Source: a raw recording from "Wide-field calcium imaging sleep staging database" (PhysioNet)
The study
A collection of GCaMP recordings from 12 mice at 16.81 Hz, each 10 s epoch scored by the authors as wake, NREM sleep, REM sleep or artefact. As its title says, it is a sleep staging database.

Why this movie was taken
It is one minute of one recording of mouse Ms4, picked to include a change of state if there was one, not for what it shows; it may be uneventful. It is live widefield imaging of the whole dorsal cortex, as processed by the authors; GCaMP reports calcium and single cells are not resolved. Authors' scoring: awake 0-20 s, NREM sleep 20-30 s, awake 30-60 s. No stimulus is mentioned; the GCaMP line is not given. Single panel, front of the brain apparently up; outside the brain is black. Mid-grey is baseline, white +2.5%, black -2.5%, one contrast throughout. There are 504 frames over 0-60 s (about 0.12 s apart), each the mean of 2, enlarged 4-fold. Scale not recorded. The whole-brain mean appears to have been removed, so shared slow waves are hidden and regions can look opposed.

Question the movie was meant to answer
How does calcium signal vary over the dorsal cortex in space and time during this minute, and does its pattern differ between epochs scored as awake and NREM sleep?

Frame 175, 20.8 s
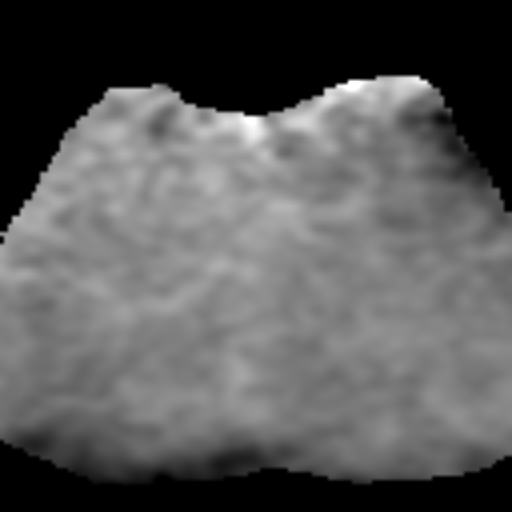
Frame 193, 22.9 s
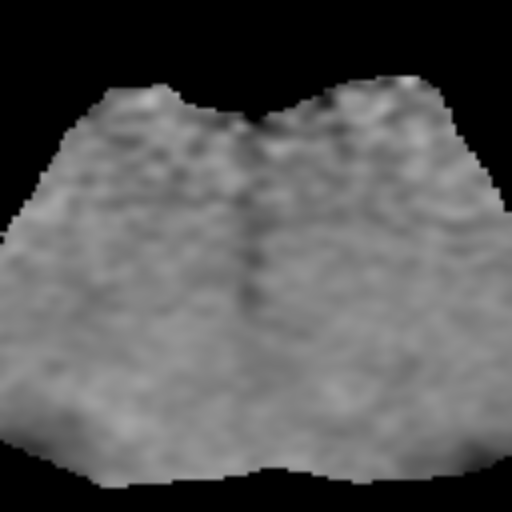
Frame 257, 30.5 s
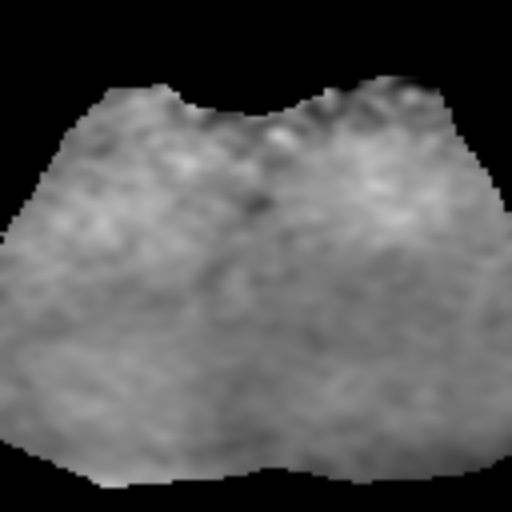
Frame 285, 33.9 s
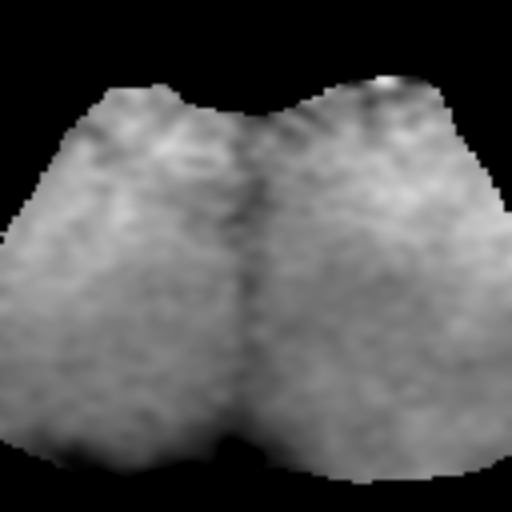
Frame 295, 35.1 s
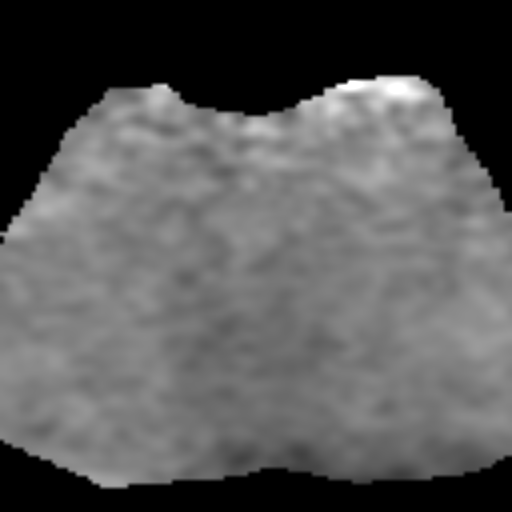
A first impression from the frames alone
A strong, long, mainly one-sided posterior event occurs while the brain border is steady, within the NREM-scored epoch. Seen: a compact patch well inside the margin reaches about +1.6% by 27.8 s and is still bright at 29.0 s, while the posterior rim is steady and no stimulus is mentioned. It is the strongest local event of the minute. Known: slow waves can be local and asymmetric, but a single up state is usually shorter. Inference: it could be repeated local firing in light sleep, an early local part of awakening, or residual blood-volume signal. An unnoticed sensory input is also possible.

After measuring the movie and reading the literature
Visual cortex flares mostly on one side
Near the end of a ten-second spell scored as sleep, a patch at the back left of a mouse's cortex, probably visual cortex, brightened for about three seconds while its right-hand partner brightened only weakly and briefly; this was seen once in six one-minute movies, and neither a link to sleep nor its cause could be tested.

One event, in 1 of 6 movies, is the whole case. Tests that would name its cause (haemoglobin, EEG/EMG, pupil) cannot be run here, and the state comparison does not support a sleep link: 1 of 14 NREM epochs against 0 of 19 wake and 0 of 3 REM, where chance alone gives 0.39.

The patch itself is real. Left posterolateral cortex reaches +1.49% at 27.7 s, stays above half-maximum for about 2.7 s and fades by 30.5 s. It peaks inside the field, falls below zero at the posterior rim, and the rim flickers less than in any 10 s average of the minute. Its lateral flank is cut by the image edge.

Its mirror region brightens only weakly at the start. From 27.4 s the left-right difference exceeds 0.75% for 2.4 s, something no other stretch of the six movies does in these regions. When the event was added artificially, the same detector found it 17 to 21 times in 21 in each movie. The first reader's 'mainly one-sided' and 'long' therefore hold. Yet measured over the whole cortex its asymmetry of 5.3 SD is ordinary, since other movies reach 4.9-8.1 SD at other sites, and this minute holds another of 1.05% at 19.5 s.

The site belongs to a bilateral posterior network, seen in this and all five other movies. I had read the event as a shared start with a one-sided tail. That is only partly safe. The early ratio moves from 0.43 to 0.70 with the phase cut, and a restored mean of +1% would make even the later ratio ordinary. The left-right difference survives, because a mean subtracted equally cannot create it; pixelwise scaled regression could contribute.

A neural calcium event is favoured, at about 60%, for its compact network-matching footprint, rapid rise and weak relation to a visible vessel. Residual blood signal remains possible, at about 25%. The midline vessel swing is common (37% of windows), so it helps neither side. Anterior brightening afterwards is also common, with six such stretches in the minute. Delta power does not separate this epoch from wake. Because the minute was chosen for a state change, timing near the switch is weak evidence of a role in waking.

The record does not describe the event; the paper was not found. The nearest opened paper is PMC5174115, on mirrored slow-wave activity; local slow waves are noted in PMC5401891. What remains new is one seconds-long one-sided example of unknown cause.

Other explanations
1. Residual blood-volume or optical signal, about 25%. For: slow fall (log-fit constant about 1.6 s, chosen window); a branch vessel visible in the event. Against: its contrast follows the patch weakly (r -0.15 in the event; -0.43 outside), though the vessel pixels were picked from event frames and this is not a haemodynamic test. The midline swing of 0.61 is no evidence either way: 37% of 3 s windows swing as much.
2. Movement or margin artefact, about 10%. For: many rim excursions in this movie; patch cut by the lateral edge; a brief left posterior dark patch at 52.8 s with the right also dark. Against: the 36.3 s artefact is brightest at the rim, this one inside; rim quieter than average.
3. Sensory input such as light or one eye opening: a sub-case of the neural reading, untestable here.
4. One sleep slow wave: disfavoured by duration (about 2.7 s). Local 0.5-3.9 Hz power in the NREM epoch, 0.087, is no higher than in wake, 0.089-0.105; mean removal and movement weaken this test, so it neither confirms nor refutes sleep.
5. Uniform fall elsewhere with the patch constant, about 3%: mean removal prevents exclusion, but the right partner would have to fall as well.
6. Epileptiform discharge, 1-2%: no test available.

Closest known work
Nearest opened: PMC5174115 (passages), a review of imaged slow-wave activity citing Mohajerani 2010 (not opened): mirrored activity across hemispheres, less synchronous without the corpus callosum. Same: large-scale bilateral imaging and a mirrored posterior network. Differs: anaesthetised, voltage dye. Left as new: only this single seconds-long one-sided example; the passages read do not show one.
PMC5401891 (passages): says slow waves may be locally restricted, states last hundreds of milliseconds, motifs change toward awakening. Differs: barbiturate, global events.
PMC7758068 (passages): bilateral correlations in neural activity and blood volume highest in NREM; sleep blood changes 2-5 times sensory ones. Makes one-sidedness less expected and keeps rival 1 open.
PMC6342525 (passages): local sleep in mouse sensory cortex, electrodes.
PMC7096182 (passages): visual areas active around ripples; one hemisphere imaged.
PMC5550430 (passages): drug-induced visual-cortex seizures, far larger than visual responses.
PMC5648115 (passages): GCaMP seed maps of visual networks; no single events in the passages.
PMC7968927 (passages): cites local variation of slow-wave activity; astrocyte imaging.

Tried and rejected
Processing: removing one brain-wide mean subtracts the same amount left and right, so it cannot create their difference if it is plain subtraction; scaled regression per pixel could leave part of one. It can shift ratios and darken other regions. Two-frame averaging and fourfold enlargement cannot make a 3 s patch. Excerpting cannot make it but does favour nearness to a state change. Repeated frames and saturation: rejected. Rim movement: not supported. Propagating wave: peak stationary; the weak posterior-edge signal at 26 s is unreliable. Separate bursts: an inversion with assumed time constants shows none clearly. Exponential fit with free offset: ill-conditioned (22 s), discarded. Delta power: uninformative. Early ratio, anterior rise and midline swing: withdrawn as evidence. Looser template scores in this minute reach 0.77 toward the right at 51.9 s (template correlation only 0.48) against 1.14 for the event; in fc2, fc5 and fc7 0.2-0.5, both sides. fc5 39.6 s is bilateral, Ms9 9.6 s dominated by other large signals.

